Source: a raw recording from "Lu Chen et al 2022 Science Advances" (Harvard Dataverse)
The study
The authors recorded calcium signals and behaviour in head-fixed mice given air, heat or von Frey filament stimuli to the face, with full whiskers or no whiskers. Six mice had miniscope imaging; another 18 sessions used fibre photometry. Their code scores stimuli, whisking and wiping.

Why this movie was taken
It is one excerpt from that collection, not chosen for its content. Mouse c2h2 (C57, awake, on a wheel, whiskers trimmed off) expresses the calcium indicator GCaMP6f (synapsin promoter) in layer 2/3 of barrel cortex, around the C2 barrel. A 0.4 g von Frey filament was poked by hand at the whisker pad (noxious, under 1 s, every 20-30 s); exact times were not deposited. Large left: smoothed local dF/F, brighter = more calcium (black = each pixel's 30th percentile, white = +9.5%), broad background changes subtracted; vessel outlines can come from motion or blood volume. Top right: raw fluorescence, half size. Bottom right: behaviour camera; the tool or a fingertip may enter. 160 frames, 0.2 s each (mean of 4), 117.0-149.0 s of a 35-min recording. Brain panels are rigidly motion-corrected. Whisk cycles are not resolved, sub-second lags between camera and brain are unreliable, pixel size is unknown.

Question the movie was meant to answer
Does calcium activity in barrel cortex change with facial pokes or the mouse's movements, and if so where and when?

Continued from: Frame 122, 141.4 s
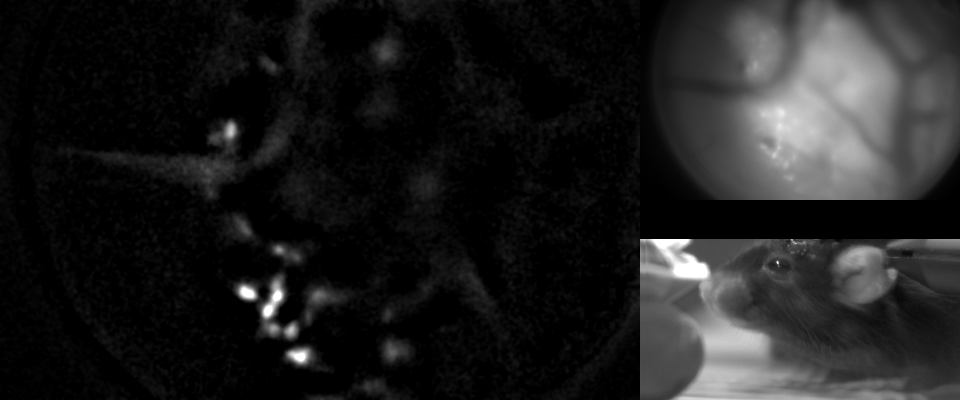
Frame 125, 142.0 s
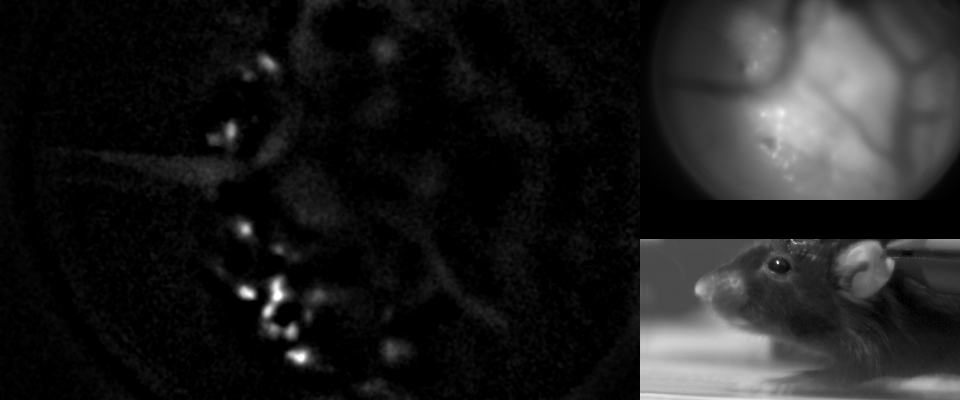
The mouse escalates from flinch to what is probably a brief forepaw swipe at its face, while layer 2/3 adds only modest local activity. At 141.6 s the eyelids close furthest and a blurred limb sweeps over the cheek and up to the snout, with streaks across the whisker pad that look like digits. The limb is already dropping at 141.8 s as the eye reopens. By 142.0 s the hand has gone, with a thin curved line, probably the filament, leaving after it, and the paws are back near the wheel. Such wiping is a known defensive response to irritating facial touch, and it follows the likely filament contact within about half a second.

Before and after the swipe, one of the pair below the large vessel brightens, from 141.2 s onward, while its partner stays dark, and a source high in the upper cluster climbs to 142.0 s. The left-edge source fades modestly while the arc source holds at the top of the display range. These rises could reflect poke input, paw contact with the skin or movement. The oblique vessel streak reshapes too, so some change around it is probably tissue motion.

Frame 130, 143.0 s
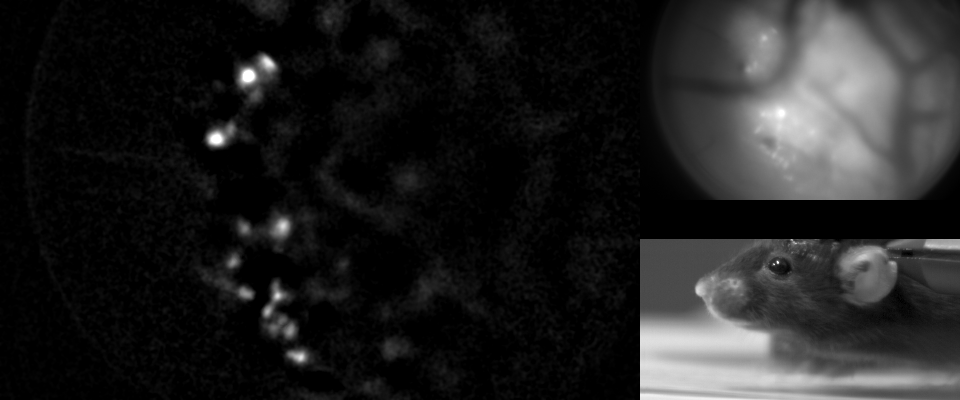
Layer 2/3 activity swings back above the large vessel as the mouse goes from the swipe to probable running. Two neurons, or tight groups of them, in the upper cluster climb steeply from 142.4-142.6 s to become the brightest by 143.0 s. Each outgrows an adjoining source that led earlier, so this is a handover between neighbours. Below the vessel, another source emerges from 142.4 s beside one that dims, while the lower arc fades gradually, as expected when firing slows.

These rises begin about a second after the flinch, late for GCaMP6f to report a direct poke response. The hand is gone and the limbs blur beneath the chest, so running or post-poke arousal is likelier; a delayed touch effect remains possible. The upper cluster also returned with probable running at 137.5 s, but there too the vessel streak faded and raw spots sharpened. A focus shift may therefore enlarge the rise, though it cannot easily explain adjacent sources diverging.

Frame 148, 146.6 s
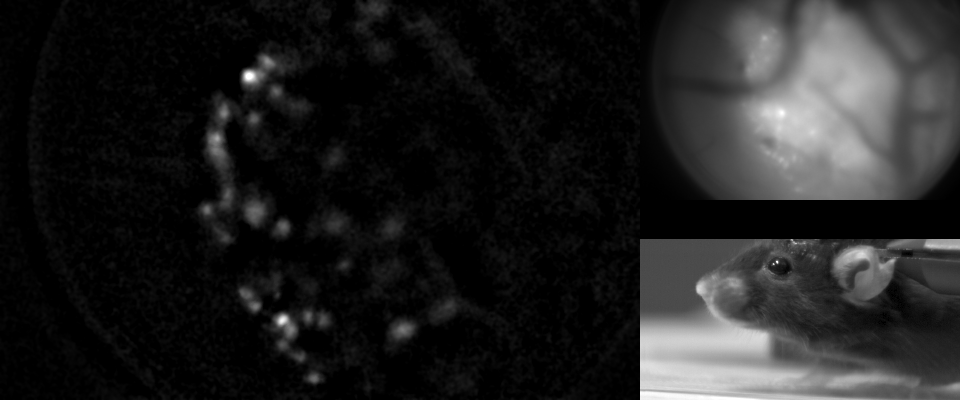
Layer 2/3 activity spreads from the two dominant upper neurons into the lower arc and then to scattered neighbours, two to five seconds after the flinch. The lower of the upper pair fades by 144.2 s, while its partner stays at the top of the display range until about 146.0 s and is still bright at 146.6 s within a shrinking halo, so their firing is not locked together. An arc source climbs to that ceiling by 143.8-144.0 s and stays active. A source below the vessel peaks earlier, near 143.4-143.6 s, and is gone by 145.6 s, and another at the vessel's lower edge peaks near 144.6 s. A separate patch beside the oblique branch strengthens to 145.4-146.0 s.

The ear turns, the trunk outline changes and the whisker-pad fur loses texture at 145.4 and 146.6 s. With no hand at the face, continuing movement or arousal is likelier than a poke, though lingering post-poke effects remain possible.

From 145.4 s a curved band joins the upper and lower groups across the large vessel's course. Its continuous shape suggests tissue shift or neuropil rather than a row of newly firing somata, and the oblique branch is faintly outlined by 146.6 s.

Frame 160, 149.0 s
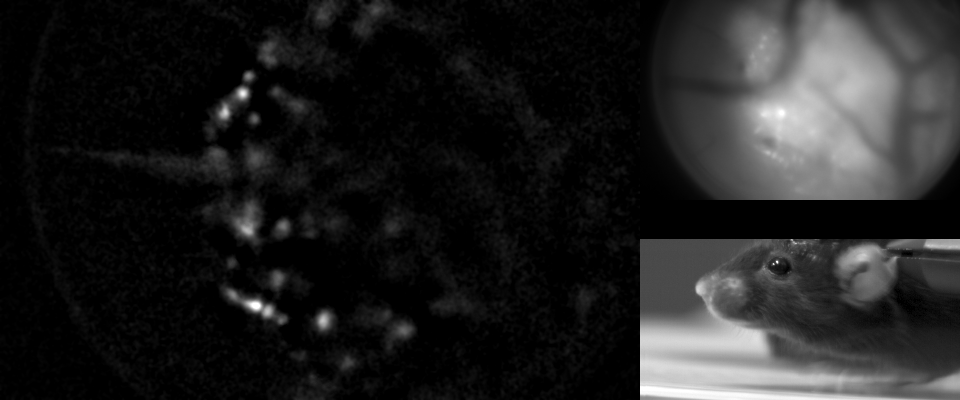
One layer 2/3 neuron, or a tight overlapping group, now fires strongly in the lower arc about six seconds after the flinch. It brightens from 147.0 s and dominates by 147.4 s. It stays at the top of the display range almost to the end, although its footprint shrinks after about 148.4 s, suggesting sustained spiking rather than one brief burst. One of the pair below the large vessel peaks near 147.8 s, and another arc source rises from 148.4 s. In the upper cluster, the leading source fades as neighbours brighten by 148.2 s.

Limbs blur beneath the chest at 147.0 and 148.6 s and the ear turns, with no hand near the face, so running or arousal is likelier than a poke. The vessel streak persists from 147.0 s. By 149.0 s raw spots sharpen as the dominant source becomes a row and its neighbour a wedge, so a focus shift may create part of that recruitment.

Across this excerpt, local activity turns over continually, and rises away from the two probable pokes are at least as strong as those near them. The neighbours that lit before the second flinch, with the body still, are the best candidates for touch, but two events cannot separate touch from ongoing activity.

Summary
Touch from the face reaches layer 2/3 of barrel cortex through brainstem, thalamus and layer 4, while movement and arousal modulate the same cells. Spiking admits calcium, and GCaMP6f reports it with a lag. Throughout, activity passed between small sets of probable somata on either side of a large vessel. From 119.4 to 120.2 s the filament lay over the whisker pad; the mouse blinked and flinched at 120.4-120.8 s, but only scattered cells brightened. It was already stepping from 117 s and stepped again afterwards, and more cells brightened at 125-127.5 s. As it stopped, around 132.7-133.7 s, the lower arc recruited new neighbours; these faded while it stood, and others lit as it ran again from 135.3 s. The filament returned at 139.5 s and probably rested on the pad by 140.7-141.2 s, when several lower cells joined in. The mouse flinched at 141.4 s and probably swiped its face at 141.6 s. Two upper sources climbed by 143.0 s during probable running, and one arc neuron dominated from 147.4 s. Vessel streaks and changing focus made some of these changes uncertain.

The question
The movie answers partly. Calcium activity clearly changes, locally and continually, beside the large vessel (117.0, 124.6, 133.7, 149.0 s). Around the second probable poke, lower-group neighbours brightened at 140.7-141.2 s with the body still, the best touch candidate, yet the strongest sources rose from 139.5 s, before visible contact. The first poke drew only weak, scattered changes. Rises far from either were at least as strong. Many accompanied probable stepping or running (124.6, 143.0, 147.4 s), but others came as the mouse stopped (133.7 s), so movement is not the sole driver. The local map removes field-wide changes. In the raw field, fluorescence fell about 5% around the first flinch, fell about 6% while the mouse stood (132.7-134.7 s) and recovered within 0.8 s of renewed running. In three other mice of this dataset it rose, by roughly 7-14%, with bursts of limb movement. This could be neuropil calcium, blood absorption or focus; in other work even calcium-insensitive GFP changes at locomotion onset (PMC12119086). With two probable contacts and no logged force, touch and movement effects cannot be fully separated.

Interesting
1. Neighbouring sources often trade activity within seconds (122.8-124.6, 142.4-143.0 s). This could mean local inhibition or shifting ensembles. However, across 70 sources the mean correlation is close to zero for neighbours and distant pairs alike, so on average neighbours act independently rather than in opposition. I am moderately sure of the turnover, but doubt a general push-pull, and focus shifts can mimic exchanges. Two-photon imaging with axial motion tracking, plus interneuron silencing, would test it.

2. The first probable poke drew a blink and flinch, the second a flinch and probable swipe (141.6 s). This could reflect sensitization, arousal or a different contact. My confidence in the difference is moderate, but in sensitization low with two events. Blinks without a hand at the face (117.2, 121.6 s) show that a blink alone does not mark a poke. Force-logged, randomised pokes scored over the session would test it.

3. The large vessel's outline brightens while the mouse stands and weakens about a second after it moves again (134-136, 140-143 s). Vessels narrowing at rest could do this, since locomotion dilates cortical arteries (PMC7556878), but so could a focus shift with posture. I am confident of the association in this short excerpt, not its cause. Imaging a calcium-independent reference channel with vessel diameter would separate them, and would show whether the bright tissue across the vessels, which adds only faint local patches, hides a diffuse signal.

